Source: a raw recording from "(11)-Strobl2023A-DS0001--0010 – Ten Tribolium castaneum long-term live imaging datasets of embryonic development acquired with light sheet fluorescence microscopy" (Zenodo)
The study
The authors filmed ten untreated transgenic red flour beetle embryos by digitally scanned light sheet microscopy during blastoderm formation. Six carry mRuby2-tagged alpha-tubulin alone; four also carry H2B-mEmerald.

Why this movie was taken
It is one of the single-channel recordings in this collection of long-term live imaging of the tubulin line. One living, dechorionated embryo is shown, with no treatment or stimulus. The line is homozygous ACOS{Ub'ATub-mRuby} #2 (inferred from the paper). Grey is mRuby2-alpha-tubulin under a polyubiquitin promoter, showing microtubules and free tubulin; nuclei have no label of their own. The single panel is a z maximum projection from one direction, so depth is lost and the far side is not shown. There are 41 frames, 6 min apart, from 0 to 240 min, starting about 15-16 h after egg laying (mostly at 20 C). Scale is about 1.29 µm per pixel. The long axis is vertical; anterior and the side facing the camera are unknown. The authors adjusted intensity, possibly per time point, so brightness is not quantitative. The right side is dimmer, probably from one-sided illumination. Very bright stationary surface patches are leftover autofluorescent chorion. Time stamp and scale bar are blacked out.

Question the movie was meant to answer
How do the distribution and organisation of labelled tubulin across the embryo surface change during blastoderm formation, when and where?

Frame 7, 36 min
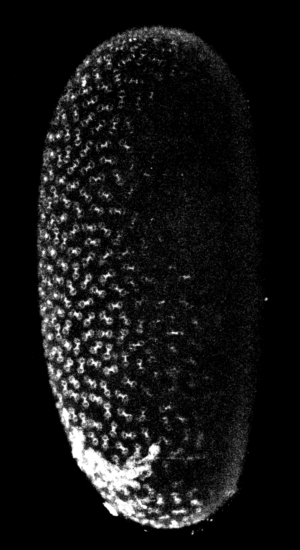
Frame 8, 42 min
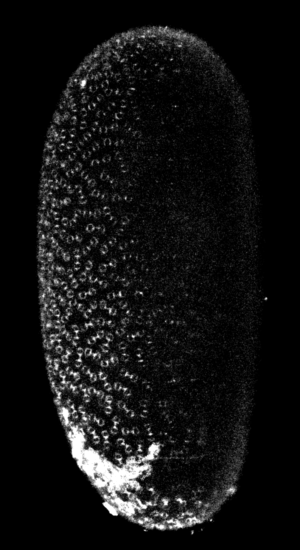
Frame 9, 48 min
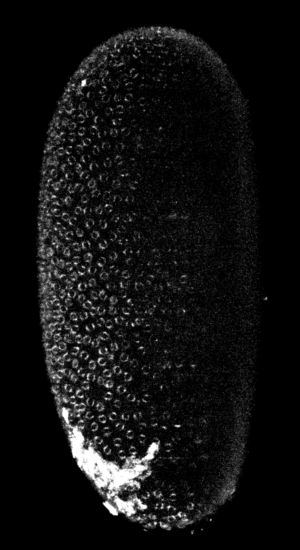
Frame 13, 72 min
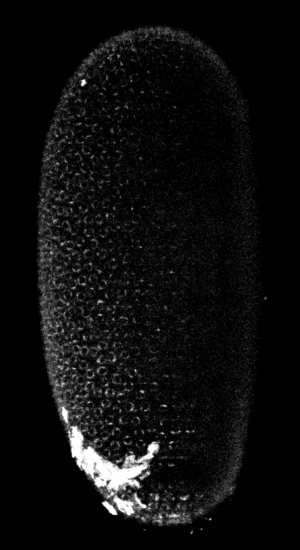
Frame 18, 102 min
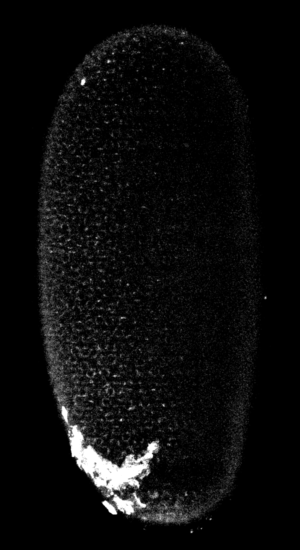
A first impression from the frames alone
Baskets missing after the second mitosis are not explained by ring size alone. After the second anaphase the daughters form only specks and haze, never rings. The notes allow that smaller nuclei could fall below resolution. However, the newborn telophase rings at 36 min were clearly resolved although they were smaller than the later interphase rings. Daughters of the second division would have to be much smaller than these to be lost at 1.29 µm per pixel. A real change is therefore plausible: weaker perinuclear nucleation, more soluble tubulin, or arrays that moved deeper or turned apicobasal, as before cellularisation in flies.

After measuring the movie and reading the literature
Tubulin rings vanish after the last filmed division
In all four beetle embryos examined, the tubulin rings seen around nuclei after earlier divisions are not detected at their earlier size after the last filmed division, and in three of them simulated shrinking and dimming by the measured amounts is mostly not enough to hide them, but the cause is unknown.

What cannot be tested here comes first. The movies are projections without a nuclear label, so nuclear size and depth after the last division are unknown, and the cause of the ring loss stays open.

After a division, daughter nuclei are outlined by tubulin rings, presumably microtubule baskets seen from above. The first reader saw rings after the first mitosis but not the second, and argued that ring size alone cannot explain this.

The loss is there. A detector for full-size rings scores 10-14 before the second mitosis of the main movie and 0.6-3.2 afterwards. In DS0002, DS0004 and DS0005 full-size rings are likewise undetected after the last filmed division, making 4 of 4 embryos; in DS0005 they had already weakened one division earlier. The premise is right too: newborn rings, about 2 px in radius, are smaller than later ones of 3.5-4 px.

Does size explain it? My earlier answer was yes, and it was wrong: that filter could not see small rings. I trained a new detector on real rings shrunk to 0.73, the fall in spindle length, dimmed to 0.6, the fall in spindle contrast, with measured noise. Such rings are found in held-out simulations with AUC about 0.95 in single frames and 0.97 in three-frame averages. Real frames 24-27 score 1.6-3.5 against 4.0-8.1 simulated, and 8 of 9 real averages score at most 3.3 against 5.3-12.5. This supports the first reader in the main movie.

Several measurements go the other way. One average, frames 27-29, scores 5.2-6.6, within or near the simulated range. Rings shrunk to half, or dimmed to 0.2, would be lost in single frames. DS0002 and DS0004 gave some higher scores for small rings, though in DS0004 the control was as high; DS0005 was not simulated. Ring contrast had already halved during the interphase before the second mitosis, so the change is not a clean step.

Projection could hide arrays that turn apicobasal or sink, averaging could blur moving nuclei, and the 1.29 µm preview with adjusted grey values loses fine rings; the original stacks may show them. The authors report fading of mRuby in this stage but, in the passages read, not ring loss.

The nearest paper opened (PMC12697561) describes fly baskets that last into cellularisation and weaken later. What is left as new is an early loss of visible rings in the beetle. I put a real change of the array at about 40% as the main cause, and a stronger shrinkage or fading than measured at about 45%. Optical sections of the two-colour siblings would decide.

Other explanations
(1) Detection limit: daughters smaller than the 0.73 ratio, signal fading beyond 0.6, noise. About 45%, so not excluded and slightly ahead of a real change. For: scale 0.5 or contrast 0.2 hides rings in single frames; authors report fading mRuby; ring contrast was falling before mitosis 2. Against: needs more than the measured ratios; spindles still reach contrast 106-124 at mitosis 2. (2) Tiny rings that persist: DS0002 frame 41 gave 5.8 at scale 0.6 in one run (frame 24 control 2.2), DS0004 frames 39-41 gave 8.1 at 0.78 but its control gave 7.4; with 60 surrogates 1.7 and 4.9. About 10%, overlaps with rival 1. (3) Drift, focus or broken frames: under 5%; late frame-to-frame correlation about 0.75-0.8 at near-zero shift. (4) Display rescaling alone: under 5%; noise-to-signal relation is nearly unchanged (a 4.5-4.6 before, 4.7-5.5 after).

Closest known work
Nearest biology, PMC12697561 (opened in part): in Drosophila, inverted microtubule baskets wrap nuclei in the syncytium and cellularisation, begin to detach from centrosomes from mid-late cellularisation, and perinuclear bundles weaken 64% during germband extension. Same: weakening of perinuclear arrays after the syncytial divisions. Different: species, later timing, optical sections. Left as new: a loss of visible rings straight after the last filmed division in Tribolium, cause unknown. PMC10602009 (opened in part): same embryos; reports signal fading only. PMC6047830 and PMC5511145 (opened in part): no such result in the passages read. van der Zee 2015 on Tribolium cellularisation was not found and not read.

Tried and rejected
My first report said shrinkage by 0.73 explains the loss; rejected. The filter in a check gave z of 3 or less on shrunk rings that are visible by eye, so it was blind at that size, not the image. Noise in a check and 30 simulations was too white (lag-1 correlation 0.16 against about 0.39-0.48 measured) and slightly too strong, which made rings look more hidden. An upsampled filter was rejected because noise raised its score. A check gave no output. Held-out profiles without a null were rejected by a check. Real-frame scores from 8-14 surrogates are less stable than those from 60.

